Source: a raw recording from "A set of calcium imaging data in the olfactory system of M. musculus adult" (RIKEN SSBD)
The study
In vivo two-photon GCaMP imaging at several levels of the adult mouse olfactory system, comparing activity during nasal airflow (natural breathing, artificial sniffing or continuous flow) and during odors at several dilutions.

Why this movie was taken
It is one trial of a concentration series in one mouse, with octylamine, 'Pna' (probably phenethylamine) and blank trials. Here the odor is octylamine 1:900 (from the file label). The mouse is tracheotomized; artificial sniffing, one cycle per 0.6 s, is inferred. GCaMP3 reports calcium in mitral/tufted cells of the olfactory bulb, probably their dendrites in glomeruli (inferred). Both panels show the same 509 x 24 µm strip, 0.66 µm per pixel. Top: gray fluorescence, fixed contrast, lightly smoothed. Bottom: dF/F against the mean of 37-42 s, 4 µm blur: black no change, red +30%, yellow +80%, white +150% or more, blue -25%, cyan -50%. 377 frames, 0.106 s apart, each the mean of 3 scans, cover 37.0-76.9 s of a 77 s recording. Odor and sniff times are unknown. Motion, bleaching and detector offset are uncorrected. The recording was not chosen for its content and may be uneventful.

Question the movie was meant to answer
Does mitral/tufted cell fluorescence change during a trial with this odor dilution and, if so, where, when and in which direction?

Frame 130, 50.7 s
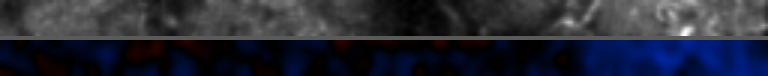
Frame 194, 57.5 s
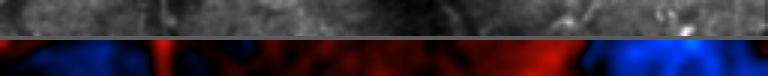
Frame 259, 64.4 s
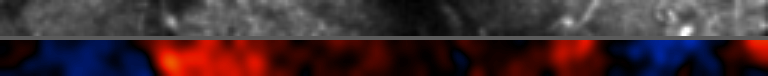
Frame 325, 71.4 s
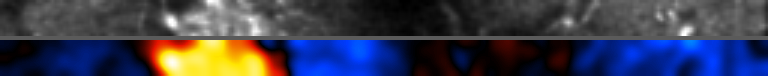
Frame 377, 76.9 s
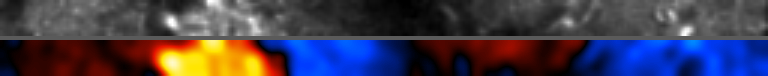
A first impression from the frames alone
One glomerular unit stays flat through the fast odor response, then climbs about 6 s later to become the strongest signal. Seen: at the 55.2 s step, tissue on both sides changes but this unit stays near baseline until about 61-61.5 s, then reaches about 50% by 66.5 s. The kymograph shows a smooth climb. From the notes: it starts 1.5-2 s earlier at octylamine 1:300 and is absent at this time in the blank and 'Pna' 1:900 trials. Known: odor-evoked input to glomeruli usually starts within one or a few sniffs. Inference: a dilution-dependent delay of about ten sniffs suggests that octylamine must build up to a threshold in mucus, or that bulb circuits recruit the unit slowly.

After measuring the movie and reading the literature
One bulb unit answers odor seconds late
In one mouse, a patch of the olfactory bulb that is probably one glomerulus stayed almost flat for about 5 to 6.5 seconds after its neighbors reacted in both octylamine trials, then climbed slowly to a large signal, about 1 second sooner in the single stronger-odor trial; why it is late is untested.

What cannot be tested comes first. There is one trial at each octylamine dilution, in one mouse, with no valve or odor trace and no imaging of sensory axons. The cause of the delay is therefore untested.

What is seen is solid. When the odor period begins, neighboring regions change at 55.4-55.7 s in 4 of 4 odor trials. The unit at about 105-180 µm, probably one glomerulus, hardly moves. At octylamine 1:900 it averages 0.00 at 58-61 s, then climbs to 0.89 by 68-70 s, the strongest signal in the strip. The climb occurs in 2 of 2 octylamine trials and 0 of 3 others before 70 s. Scan averaging and blur act over fractions of a second and cannot make such a delay; shifts are small, nothing saturates, and the same fine structure lights up both times (r = 0.98).

The onset is 60.3-60.4 s at 1:300 and 61.0-61.9 s at 1:900 over all fit windows; by level the lead is 0.7-2.3 s. The first reader's 1.5-2 s is within that range. Order and dilution are confounded, so dilution dependence is a lead only. The further jump near 70.5 s also occurs, smaller, in Pna trials when sniff modulation stops, and is a separate event.

Three results complicate the proposed build-up in mucus. At 1:900 the onset overlaps the probable odor end, 61.3-61.9 s, as an odor-removal response would; at 1:300 it precedes it by about 1 s, although the neighbor M steps down no earlier in that trial. Octylamine acts early: the unit at 25-90 µm loses half or more of its sniff modulation within 3 s in both octylamine trials, and less in the blank. And at the stronger dose the unit declines from 66 to 70 s while at the weaker dose it still rises, which simple retention does not predict.

I still favor slow build-up to a receptor threshold, in the nose or on delivery surfaces, at about 45%. Slow circuit recruitment (25%), odor removal (18%), order effects (9%) and artefact (3%) remain. The fast step may itself be partly solvent or valve effect, because M is not larger at 1:300 and Pna evokes it too.

Glomeruli that rise slowly and peak long after the stimulus are in print (PMC6397951), as are concentration-dependent post-odor responses (PMC6768483). What is left is a mitral/tufted example with an amine and a flat period of 5-6.5 s. The likely source paper could not be read. Varied stimulus duration, as in PMC3578271, with a photoionization trace, would decide between the rivals.

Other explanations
1. Slow bulb-circuit recruitment or release from inhibition (about 25%). FOR: early loss of sniff modulation in L and the end patch in octylamine trials, and U's own modulation falls to 0.001-0.01 near 61 s. AGAINST: no clear dip of mean U; U modulation was already small (about 0.03); part of the end-patch modulation loss also occurs in the blank (0.084 to 0.04-0.06). Sensory input was not imaged.

2. Response to odor removal (about 18%). FOR: at 1:900 the onset window 61.03-61.87 s overlaps the inferred odor end: last high sniff peaks in Pna about 61.3-61.5 s, step-down midpoints of M and end patch 61.5-61.9 s in Pna. AGAINST: at 1:300 the onset (60.26-60.42 s) is about 1 s before that, while M in that same trial steps down no earlier (midpoint 62.25 s; 62.35 s at 1:900), so an earlier valve closing is not seen. 0 of 3 non-octylamine trials show it.

3. Trial order, carry-over or state (about 9%). FOR: dilution is confounded with order (file 14 is 1:300, file 15 is 1:900), one trial each. AGAINST: resting U fluorescence is similar (0.182 and 0.187); the later Pna trials have no climb before 70 s. This rival concerns the dilution effect more than the climb.

4. Movement, focus, averaging or display artefact (about 3%): checks speak against it. Movement in depth was not measured directly; the matched fine pattern makes it unlikely.

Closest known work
NEAREST: PMC6397951 (Homma 2019; opened): with 2 s aldehyde pulses some glomeruli show 'a slow-rising calcium signal that peaked long after the stimulus offset', depending on the glomerulus-odor pair. Same: selected glomeruli rise late and outlast the odor. Differs: wide-field, synapsin promoter with mixed cell types, aldehydes, no concentration series for that case. Left as new here: a mitral/tufted unit, an amine, a flat period of 5-6.5 s, and an earlier onset in the single stronger-dose trial.

PMC6768483 (opened): lateral-bulb glomeruli respond after odor removal, mainly at 0.1% and not 1%, linked to flow or pressure change. Same: late, concentration-dependent. Differs: sensory input, lateral bulb, locked to vacuum onset; here the 1:300 onset precedes the inferred odor end and the blank lacks the climb.

PMC7073388 (opened): isopentylamine and phenylethylamine, 2 s pulses, GCaMP3 including mitral/tufted cells; latency timed from the first inhalation. Same: amines, indicator, cell class. Differs: TAAR glomeruli, other amines; the passages read describe no delay of several seconds.

PMC3578271 (opened): juxtaglomerular OFF cells; three stimulus durations separate an OFF response from a delayed ON response.

PMC9352350 (opened): washing of eductors to limit odorant adsorption; no match for octylamine. PMC6826284 (opened): solubility and nasal deposition; no delay of seconds in passages read. PMC6674558 (Spors 2006) could not be opened.

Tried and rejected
My earlier claim that the lead is 1.3 s and not 1.5-2 s is withdrawn: it depends on the measure, 0.6-2.3 s. My earlier claim that all sub-regions start at fixed times is not used: the 1:900 hinge moves 0.8 s with the fit window. Motion, duplicates and saturation: none of note. Spontaneous drift: slopes in 37-55 s at most 0.020/s. Common airflow effect: the blank has a small step but no climb. Odor-removal trigger: not excluded at 1:900, argued against at 1:300. Hinge fits for N, end patch and bright blob were unstable; the step-down fit of the 1:300 end patch hit its width bound; none is used. The sliding lock-in smears onset times, so non-overlapping blocks were run. The post-70 s increment in Pna matches the late U pattern at 1:900 in one of two Pna trials only (r = 0.81 and 0.26) and is not used. First script failed. No search remained for OFF responses.

